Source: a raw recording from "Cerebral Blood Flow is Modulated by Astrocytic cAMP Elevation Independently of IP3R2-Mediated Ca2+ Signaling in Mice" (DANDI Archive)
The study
The authors ask whether raising cAMP in astrocytes, which wrap brain vessels, changes vessel diameter, and whether this needs calcium release through IP3R2. Astrocytes of test mice express bPAC, an enzyme that makes cAMP under blue light.

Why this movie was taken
It is one of many recordings, from the control group compared with bPAC mice; it was not chosen for what it shows. Female, 12 weeks, ketamine-xylazine anaesthesia; somatosensory cortex from above, one-photon macroscope. The file metadata name an Itpr2 mutant strain, but the caption says only control, so the genotype is uncertain. Albumin-mScarlet makes blood plasma bright. Left: fluorescence. Right: smoothed change from the first 18 s, -5% black to +5% white, mid-grey none; bright lines along both walls mean widening, dark lines narrowing, one of each movement. Blue light: 18.9 to 19.9 s; its leak may dim all vessels. Clip 0 to 119.2 s, 150 frames 0.8 s apart, each averaging 4 raw frames; an excerpt of a longer recording. Sideways shifts were corrected and broad brightness changes divided out, so overall changes are hidden; bleaching can slowly brighten vessels. Scale not recorded.

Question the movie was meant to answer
Does the diameter of surface vessels change after a blue-light pulse in a control mouse and, if so, where and when?

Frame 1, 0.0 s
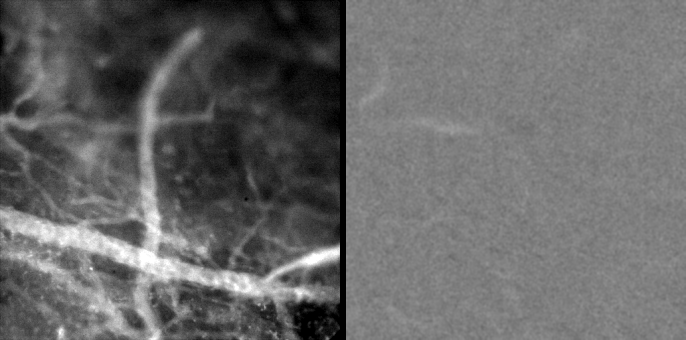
Vessels on the surface of the somatosensory cortex carry blood whose plasma is labelled with albumin-mScarlet, so the marker outlines the lumen rather than the wall. A broad oblique trunk is met or crossed by a long, smooth vessel, while thinner branches fan out from a common base at one edge of the field, and one of them runs across to the long vessel. Without flow direction or a wall marker, arteries and veins cannot be assigned securely. In pial arterioles generally, smooth muscle sets diameter: rising calcium contracts it, and cAMP or cGMP signalling relaxes it. Veins have less contractile muscle and change calibre less. Astrocyte endfeet, which wrap vessels within the cortex, can release vasoactive signals. The blue pulse tests whether light itself, or spontaneous activity, moves these vessels when astrocytes lack bPAC and should make no extra cAMP.

The pulse is still about 19 s away, and most vessels are near their baseline calibre, with no paired wall lines along the trunk or the long vessel. The thin tree differs: its cross-running branch and a curved side branch carry slightly more plasma signal than their 18 s average. In a lumen this narrow, a single line could mean slight dilation, or blood with fewer red cells, which in labelled plasma pass as dark shadows [PMC10495839]. One frame cannot separate these.

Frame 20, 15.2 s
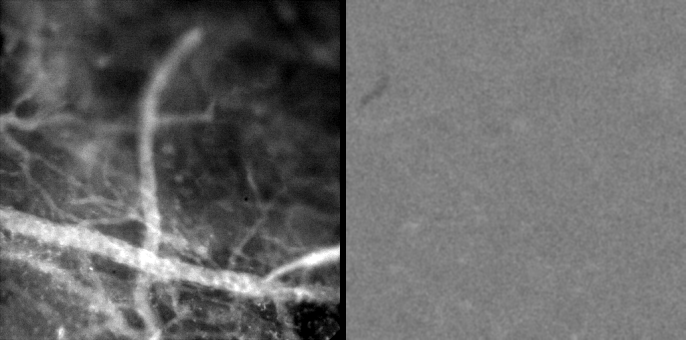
The thin tree is already carrying moving slugs of plasma-rich and red-cell-rich blood before any blue light. In the cross-running branch a bright stretch lies beside the long vessel at 4.8 s, nearer the base at 5.6 s and is gone by 6.4 s; a low stretch follows at 8.0 s. The two oblique vessels near the trunk gain signal at 8.0 s and then nearer the base at 8.8 s. These shifts fit blood draining from small branches into a larger base, as in a venous tree, better than smooth muscle changing its tone. Neighbouring branches also have opposite signs, which a focus shift would not give.

At 11.2 s several vessels change in one frame: a short stretch of the cross-running branch turns low while a blurred band in the upper field and an arched vessel below the trunk faintly gain. The cross-running branch is high again near 13 s. The curved side branch changes more slowly, above average until about 8 s and below it from about 10 s, so vasomotion remains possible there.

The trunk and long vessel show no sustained wall movement. A light response in the thin vessels must outlast or exceed these spontaneous swings.

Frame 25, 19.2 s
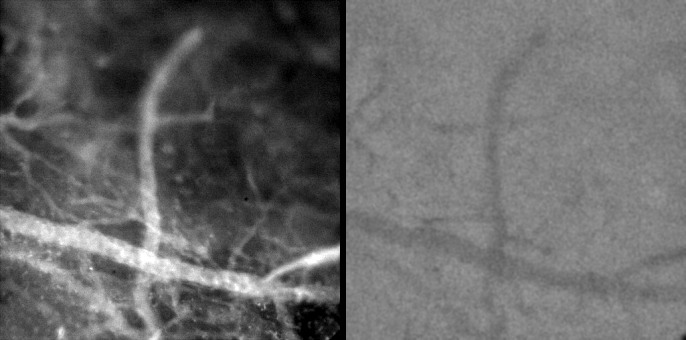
The blue pulse is now on, but no vessel shows a resolved calibre response. Trunk, long vessel and side branches all lose relative plasma signal within one 0.8 s frame, across the full lumen rather than as dark lines along both walls. Constriction would first remove signal at the lumen edges, and smooth muscle would be unlikely to act this fast and uniformly in vessels of every size. Blue-light leak lowering vessel contrast is therefore the likely cause, and it could hide a very small wall movement until the light goes off.

Just before the pulse, a middle stretch of the cross-running branch is low at 16.8 s, fainter and a little nearer the base at 17.6 s, and replaced by a high stretch nearer still to the base at 18.4 s; the curved branch recovers, then dips faintly. Such brief, patchy reversals fit red-cell-rich and plasma-rich blood passing through the lumen better than vasomotion.

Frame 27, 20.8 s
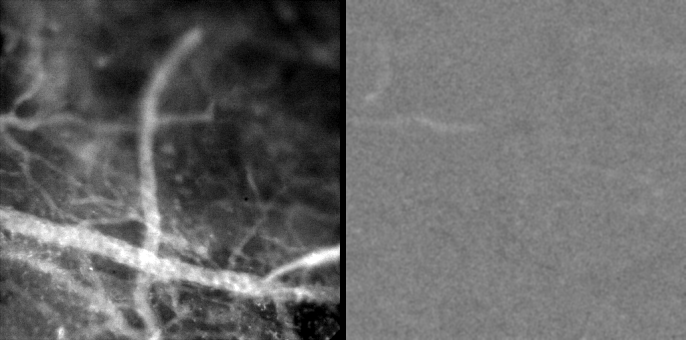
With the pulse over, the trunk and long vessel return almost to baseline plasma signal at 20.0 s and show no paired wall lines at 20.8 s. Relaxing or contracting smooth muscle would not be expected to reset every vessel this abruptly, so the recovery supports light leak as the cause of the dimming and gives no sign that it hid a lasting calibre change.

The thin tree now gains plasma signal: between 20.0 and 20.8 s, about 2 s after light onset, the cross-running branch rises along much of its length up to near the long vessel, and part of the curved branch rises with it. Slight dilation is possible; in other work, light alone relaxed cortical arterioles of mice without any opsin, including under ketamine-xylazine [PMC5290324]. But the cross-running branch carried an almost identical gain at 18.4 s, just before the light, and others at the start and near 13 s, so another spontaneous slug of plasma-rich blood is more likely. Persistence or growth would favour a light response.

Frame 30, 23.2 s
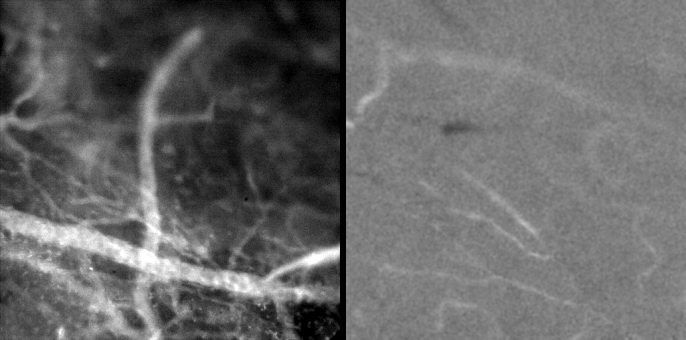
Many thin vessels fill with signal almost together about 4 s after light onset, which could mean a burst of plasma-rich blood or an arteriolar network starting to dilate. Faint traces at 22.4 s become clear lines one frame later: two oblique ones near the trunk, others below the trunk and near the far edge, plus a broad, out-of-focus band crossing the upper field. The curved branch, rising steadily since 20.8 s, also stays high. The trunk and long vessel show no paired wall lines.

The cross-running branch does the opposite: its gain is gone by 21.6 s, and its middle stretch, between the base and the long vessel, turns distinctly low by 23.2 s. The same combination, with the upper band high and this branch low, appeared much more weakly at 11.2 s, and the oblique vessels gained faintly at 8.0 s, so the pattern does not need light.

Light-evoked relaxation of smooth muscle without bPAC is possible, and light could still have made this burst stronger. A focus shift is unlikely because the image stays as sharp as in neighbouring frames and the trunk and long vessel do not change. Signal that stays and grows would favour dilation; signal that moves along the lumens would favour passing blood.

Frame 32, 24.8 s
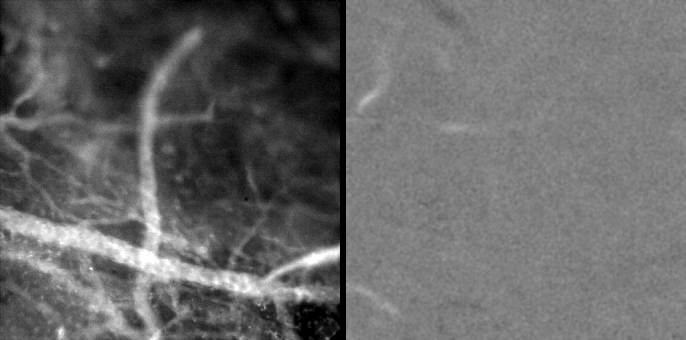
The thin vessels are carrying a short-lived slug of plasma-rich, red-cell-poor blood rather than dilating. Between 23.2 and 24.0 s the bright stretches in the two oblique vessels near the trunk shift along the same paths, toward the field edge where the thin tree begins, and the upper band retreats toward that same side. By 24.8 s almost all these lines are gone; only the curved branch's lower end and a short vessel beyond the trunk stay high. Relaxed smooth muscle would not usually reset in 1.6 s, and a focus shift would not travel along a lumen.

Out-of-focus vessels beyond the long vessel join in one frame later than the rest, at 24.0 s, and their signal extends away from the long vessel toward the far edge. They therefore seem to drain the other way from the thin tree.

The cross-running branch flips from low to high in its middle stretch between 24.0 and 24.8 s, supporting changing red-cell content. If the shifts follow flow toward the tree's base, the tree is probably venous, though 0.8 s sampling leaves single events uncertain. The trunk and long vessel still show no wall movement.

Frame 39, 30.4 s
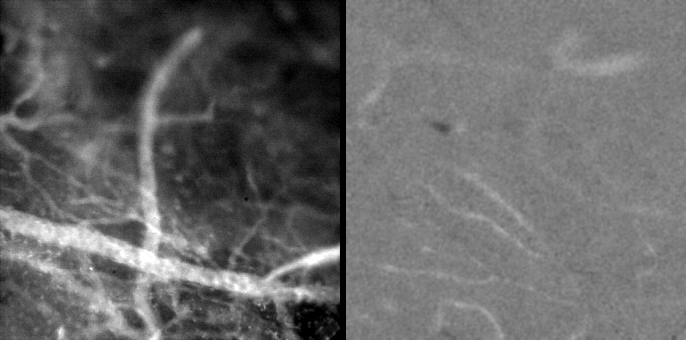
Separate thin vessels fill again with relatively plasma-rich blood, in a second burst about 7 s after the first. The two oblique vessels near the trunk are near baseline until 29.6 s, then brighten along much of their lengths within one frame, together with vessels below the trunk. A shared upstream supply of red-cell-poor blood could link them; such abrupt, repeated filling suits sustained arteriolar relaxation poorly. Weaker versions of this filling occurred before the light, at 8.0 and 11.2 s, so repetition alone does not point to the pulse.

The cross-running branch holds extra plasma signal at 25.6–27.2 s, then has a small low spot beside a high one at 30.4 s, probably passing red-cell content. The curved branch stays high until 29.6 s and is now fading, much like its roughly 8 s high phase before the pulse.

An out-of-focus, hook-shaped vessel in the upper field fills at its bend at 28.0 s and along its whole arm by 28.8 s, then holds a steady signal. Filling from one end fits plasma entering a path that red cells have left, better than slow dilation. The trunk and long vessel show no sustained paired wall movement.

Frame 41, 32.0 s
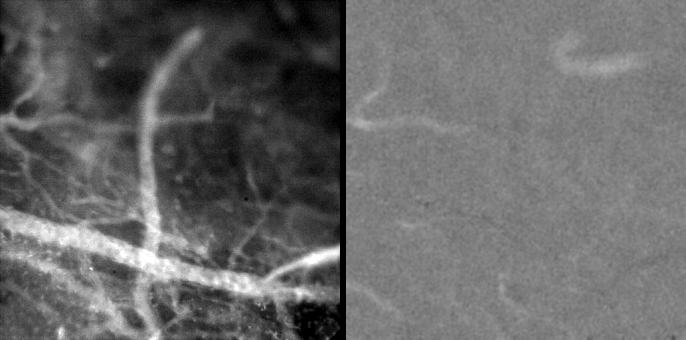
The thin tree is probably draining relatively plasma-rich blood toward its base at the field edge, which supports a venous tree. In the two oblique vessels near the trunk, the bright stretches at 30.4 s are replaced by stretches nearer the base along the same paths at 31.2 s, and by 32.0 s both are almost at baseline. A vessel below the trunk shows a similar shift toward that edge. In other tissues, arteriolar dilation can spread upstream along a wall, but relaxed muscle would not be expected to recover behind it within a second.

By 32.0 s, the cross-running branch gains signal from the base almost to the long vessel, with no low spot left. The curved branch is not simply fading: its lower end stays slightly high and meets this gain at the base.

The hook-shaped upper vessel keeps the same strong signal along its whole length. A level that neither grows nor decays is what a lumen holding mostly plasma would show; a fixed dilation cannot be excluded, because its walls are out of focus. The trunk and long vessel show no paired wall movement.

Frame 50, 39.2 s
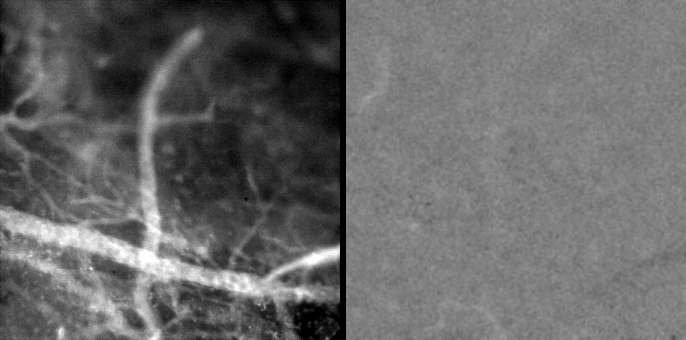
The hook-shaped upper vessel loses its plasma-rich column all at once. It holds a nearly constant signal for about 10 s, through 37.6 s, then is back at baseline along its whole length by 38.4 s. Relaxed smooth muscle would usually regain tone more gradually. Plasma supplied without many red cells, and then replaced when red cells return, would fit this plateau and sharp end. Individual red cells are not resolved here.

The thin branches keep flickering: the cross-running one is near baseline at 33.6 s, weakly high again at 34.4 and 38.4 s, then back to baseline at 39.2 s, while the curved branch remains slightly high. An arched vessel below the trunk fills at 33.6 s and keeps signal mainly at one end a frame later, again like blood passing through.

About 20 s after light onset, the trunk and long vessel still show no paired wall movement. The side vessel joining the trunk looks faintly low, but it has been losing signal at a nearly constant rate since before the pulse, across its lumen rather than at its walls. That steady loss suits slow bleaching, or another gradual brightness change, better than narrowing caused by light.

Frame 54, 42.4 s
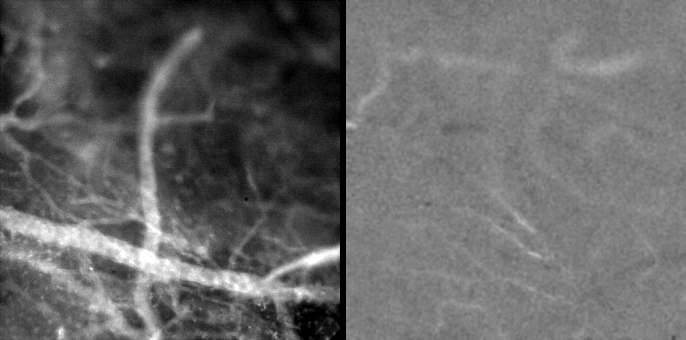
Thin vessels probably receive a third burst of relatively red-cell-poor plasma, about 12 s after the second, following a lull at 40.8 s. At 42.4 s the upper band, the curved branch, the two oblique vessels near the trunk and several vessels below it brighten within one frame.

The hook-shaped upper vessel refills slightly earlier, faintly at its bend at 40.8 s and strongly along its arm by 41.6 s, so plasma again enters from the bend. It also led the 30.4 s burst, but it stayed at baseline through the strong 23.2 s burst, so its filling looks like a local gap in red-cell supply rather than the start of each burst.

The middle of the cross-running branch turns low at the same moment as its neighbours brighten. That is the third time, after 23.2 and 30.4 s, and the opposite sign within one network suggests that blood rich in red cells is being sent down this path while plasma fills others. It also argues against a uniform focus shift.

The uneven gaps of about 7 and 12 s suggest intermittent flow rather than a sustained response to light. The trunk and long vessel still show no paired wall movement.

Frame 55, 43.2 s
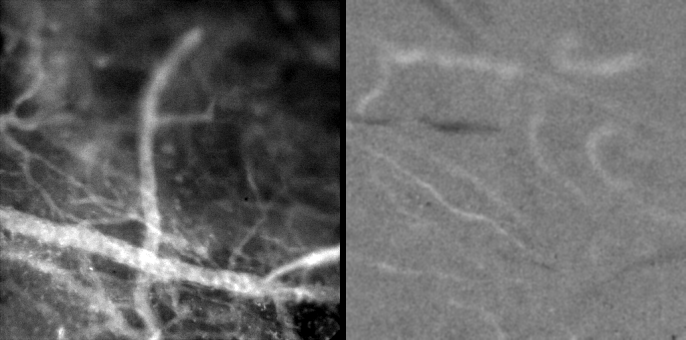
The third burst probably drains toward the thin tree's base, as the first two did. In the two oblique vessels near the trunk, the bright stretches at 42.4 s give way to longer ones nearer the base along the same paths. A short low stretch now lies at the far end of one path, as if blood richer in red cells follows the plasma. Such replacement is hard to explain by smooth muscle relaxing and recovering, although 0.8 s sampling could still mislead about direction in a single event.

The cross-running branch goes the other way: its low stretch deepens and lengthens, and another low stretch appears near the base, while the curved branch and upper band stay high. Streams of different red-cell content converging on one base would fit a vein, though uneven splitting of red cells in an arteriole remains possible.

Out-of-focus vessels beyond the long vessel, one of them C-shaped, also gain signal. The trunk and long vessel show no paired wall movement, and the side vessel continues its slow, even loss of signal across the lumen.

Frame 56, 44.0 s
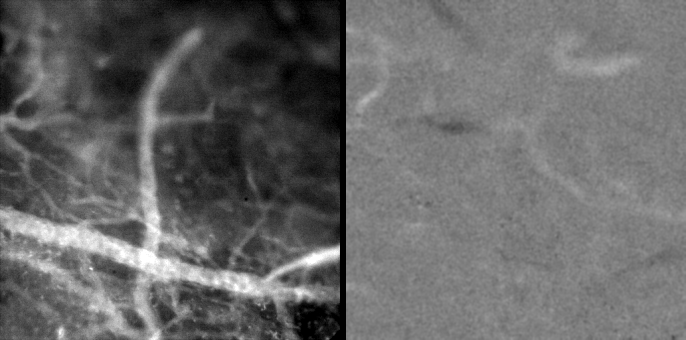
The third burst clears from most thin vessels within one 0.8 s frame, as a passing column of plasma would and relaxing muscle usually would not. The two oblique vessels near the trunk, the upper band and the C-shaped vessel beyond the long vessel return almost to baseline, while the curved branch stays high at its lower end.

The out-of-focus vessel that meets the cross-running branch at the long vessel now carries signal over a longer path, from that meeting point all the way to the far field edge. At 42.4 and 43.2 s its signal covered only the part nearer the long vessel, so plasma appears to run away from the meeting point, as it did at 24.0 s. This vessel is therefore unlikely to feed the cross-running branch; the two seem to lead blood in opposite directions from a common supply.

The cross-running branch loses its low stretch near the base, but its middle one shortens without clearly moving. Slow blood rich in red cells could linger there; local narrowing is also possible.

The hook-shaped vessel holds its gain, and the trunk and long vessel show no paired wall movement.

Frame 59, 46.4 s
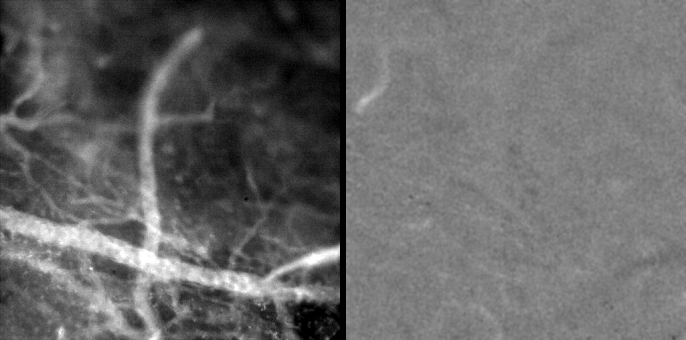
The cross-running branch receives a weak slug of plasma-rich blood that runs toward the base. At 44.8 s a gain spans the branch's middle and the part beside the long vessel; at 45.6 s a fainter gain lies nearer the base, and by 46.4 s it is gone. This supports drainage toward the base, and so a venous tree, although the signal is weak. The out-of-focus vessel beyond the long vessel is almost back to baseline at 44.8 s; because its own signal ran away from the meeting point, the slug probably enters from another vessel there.

The branch's low stretch becomes slightly high within one frame, so the local narrowing I left open at 44.0 s now looks unlikely; red-cell-rich blood has moved on.

The hook-shaped upper vessel empties at its bend first: its hook is clear at 44.8 s, only part of the arm remains at 45.6 s, and nothing at 46.4 s. It also filled from the bend, so plasma probably flows from bend into arm.

The curved branch stays high at its lower end. About 27 s after light onset, the trunk and long vessel show no paired wall movement.

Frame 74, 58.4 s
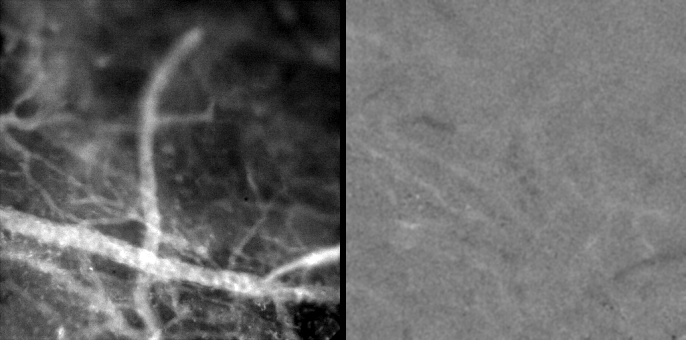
Plasma-rich and red-cell-rich blood keep alternating, and another many-vessel burst passes at 57.6 s, about 39 s after light onset. In that frame the upper band, the oblique vessels, the arched vessel and vessels beyond the long vessel gain while the middle of the cross-running branch turns low. By 58.4 s the arch and upper band have cleared, both oblique vessels remain weakly high nearer the base, and the low stretch is fading.

Smaller slugs run toward the base before this. One oblique vessel is high in its far part at 47.2 s and near the base at 48.0 s, then again far at 49.6 s and along most of its length to the base at 50.4 s. That order supports a venous tree.

The curved branch ends its long plasma-rich phase gradually: its gain, present with fluctuations since about 21 s, is still clear at 50.4 s, faint at 52.8 s and gone by 54.4 s, with a slight low signal at 58.4 s. A small vessel regaining tone or red cells slowly returning would look alike, and the branch was also high before the light.

The side vessel keeps fading evenly across its lumen. The trunk and long vessel show no paired wall movement.

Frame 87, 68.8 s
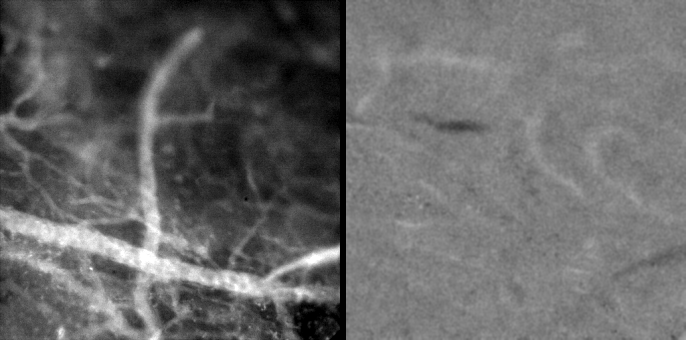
The thin vessels enter another burst, about 49 s after light onset and 11 s after the one at 57.6 s. By 68.8 s the upper band and two curved, out-of-focus vessels beyond the long vessel gain plasma signal, while the cross-running branch, high at 65.6 s, turns strongly low in its middle and near the base. This nearly repeats the 43.2 s pattern. A depth movement of the brain could brighten some vessels and blur others, but the image stays as sharp as in neighbouring frames, the trunk and long vessel do not change, and the sharp side branch beyond the long vessel does not darken. Red-cell-rich blood filling one path while plasma fills others is more likely.

Before the burst, a gain in the cross-running branch spans its middle at 64.0 s, most of its length at 65.6 s and mainly its base end at 67.2 s, again consistent with drainage toward the base. The curved branch brightens at its lower end first, before the upper band.

The trunk and long vessel show no paired wall movement; the side vessel continues to fade across its lumen.

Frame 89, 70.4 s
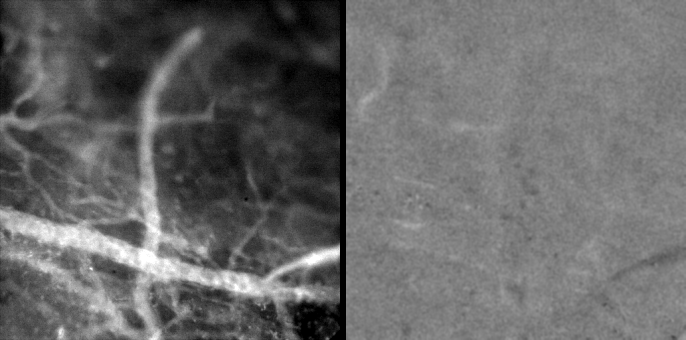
The burst clears unevenly, as separate streams of blood would. By 69.6 s the upper band and the two out-of-focus vessels beyond the long vessel are almost back to baseline, yet the cross-running branch keeps its middle low stretch and the curved branch remains high even at 70.4 s.

At 69.6 s a blurred gain runs beside that low stretch and joins the branch toward its base, where low signal has become high. This is probably plasma-rich blood arriving along a neighbouring vessel that joins the branch, while red-cell-rich blood still fills the main path; the two streams meet as tributaries of a vein would. By 70.4 s the low stretch has given way to a weak gain reaching toward the long vessel, so lasting constriction or blockage is unlikely.

The trunk and long vessel show no paired wall movement about 51 s after light onset. The side vessel is still fading evenly, with no dark lines at its walls.

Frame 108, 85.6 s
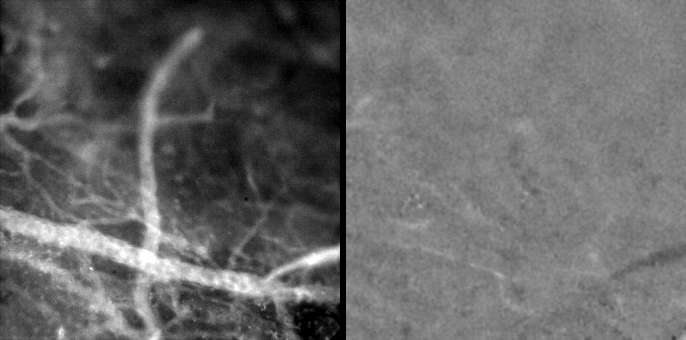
The trunk gives its first possible sign of wall movement: along its margin facing away from the thin tree, a faint plasma gain that has been growing slowly is clear by 80.8 s and still present at 85.6 s. The trunk's apparent width is now about 1–2.6% above its starting value, but the gain is unequal on the two sides and the opposite wall has only a short gain near a joining thin vessel, so slight widening is unproven. The line also bends into a small vessel below the trunk, so a thin vessel filling alongside it is probably a better explanation. Such a slow drift, most of it after about 60 s, is weak evidence for a light response.

Plasma content elsewhere is still intermittent. The cross-running branch is high toward the base at 72.8 s; at 75.2 s a weak burst lifts the upper band and a vessel beyond the long vessel while the branch's middle dips; by 76.8 s the branch is strongly high again from the base to near the long vessel. The curved branch brightens strongly at its lower end by 80.8 s, and the hook-shaped upper vessel refills at 82.4–83.2 s while the cross-running branch stays quiet; both have largely cleared by 85.6 s.

The side vessel fades across its lumen, which suits lower signal in the plasma better than narrowing. The long vessel shows no paired wall movement.

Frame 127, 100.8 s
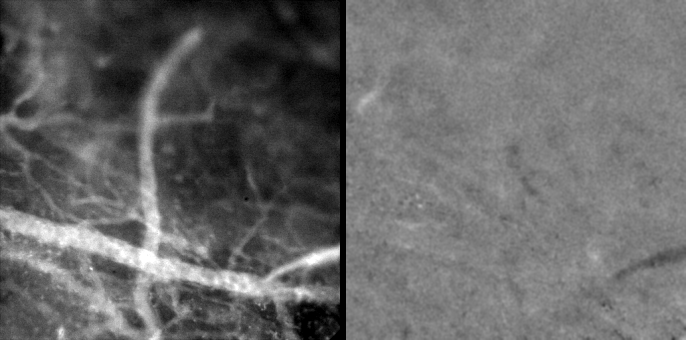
The thin vessels keep swapping plasma-rich for red-cell-rich blood, with no sign of a shared calibre change about 82 s after light onset. The two oblique vessels near the trunk are high near the base at 88.0 s and mostly quiet by 90.4 s, when a thin vessel running toward the long vessel is high instead; that too is gone by 92.8 s. At 96.8 s the upper band gains in one frame while the cross-running branch breaks into high and low patches, a weak version of the earlier bursts.

A fine loop below the trunk is distinctly low from about 87 to 92 s and recovers only gradually, still slightly low at 95.2 s. It was also low before the light, near 9 s. It is probably a capillary packed with slow red cells, although narrowing would look alike.

The curved branch brightens more slowly, faintly at 90.4 s and peaking near 99 s at its lower end. Slow dilation or lingering plasma would fit, but its similar phase before the pulse argues against light.

The trunk's one-sided line weakens a little by 100.8 s without a matching opposite wall, so widening is still unproven. The side vessel keeps fading along its lumen; the long vessel shows no paired wall movement.

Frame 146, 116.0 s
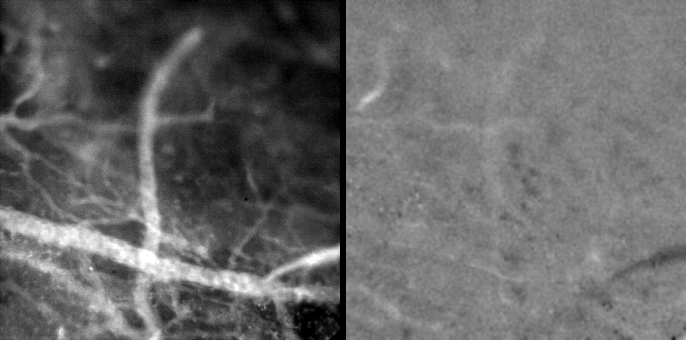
The curved branch goes through another slow plasma-rich cycle, about 13 s after the last: its gain has almost gone by 104.8 s, is strong again by 108.8 s, peaks around 111–114 s and is easing only slightly at 116.0 s. Local vasomotion, or red cells repeatedly thinning out in one path, could cause this. Its similar swing before the pulse makes light an unnecessary cause. A weak many-vessel burst passes at 107.2 s, with the upper band and oblique vessels high and the cross-running branch slightly low, so the intermittent flow continues.

The long vessel's plasma signal, which has crept up across its lumen since about 30 s, becomes easier to see after about 110 s, and at 116.0 s the cross-running branch is also faintly high. The gain is strongest in the centre of the lumen, whereas dilation should show most at the two walls, and the vessel's width stays within about 1% of its starting value. Slow bleaching of the background, fewer red cells or a small depth drift is more likely.

The trunk's one-sided line strengthens again, still without a matching opposite wall along most of its length. The side vessel is darker than before, but narrowing is unproven. About 97 s after the light, no vessel shows a resolved calibre response.

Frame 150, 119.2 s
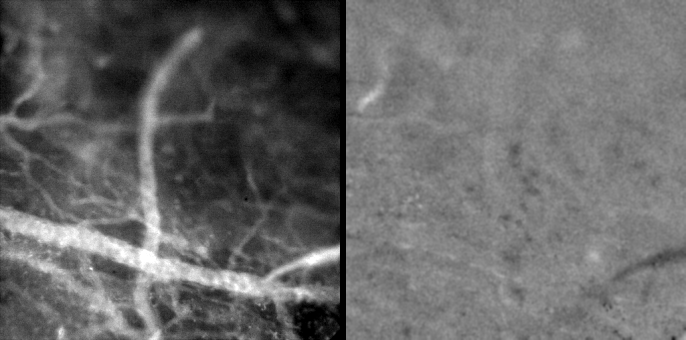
The cross-running branch probably receives one more short slug of plasma-rich blood. Its gain strengthens at 116.8 s from the base to the long vessel, has largely gone at 117.6 s, and is only weakly present near the base at 119.2 s. Relaxed smooth muscle would be unlikely to recover this quickly. The long vessel's faint gain wavers and weakens without wall lines, so steady bleaching alone, one option I gave at 116.0 s, does not explain it; changing red-cell content or small depth shifts remain possible.

The curved branch stays high at its lower end, in its slow cycle. The trunk's one-sided line persists faintly, and the side vessel stays low along its lumen; neither shows a matching pair of wall lines.

About 100 s after the light, no surface vessel has shown a resolved diameter response. The thin tree fluctuated before and after the pulse, so light is not needed to explain it. Very small or slow calibre changes cannot be excluded.

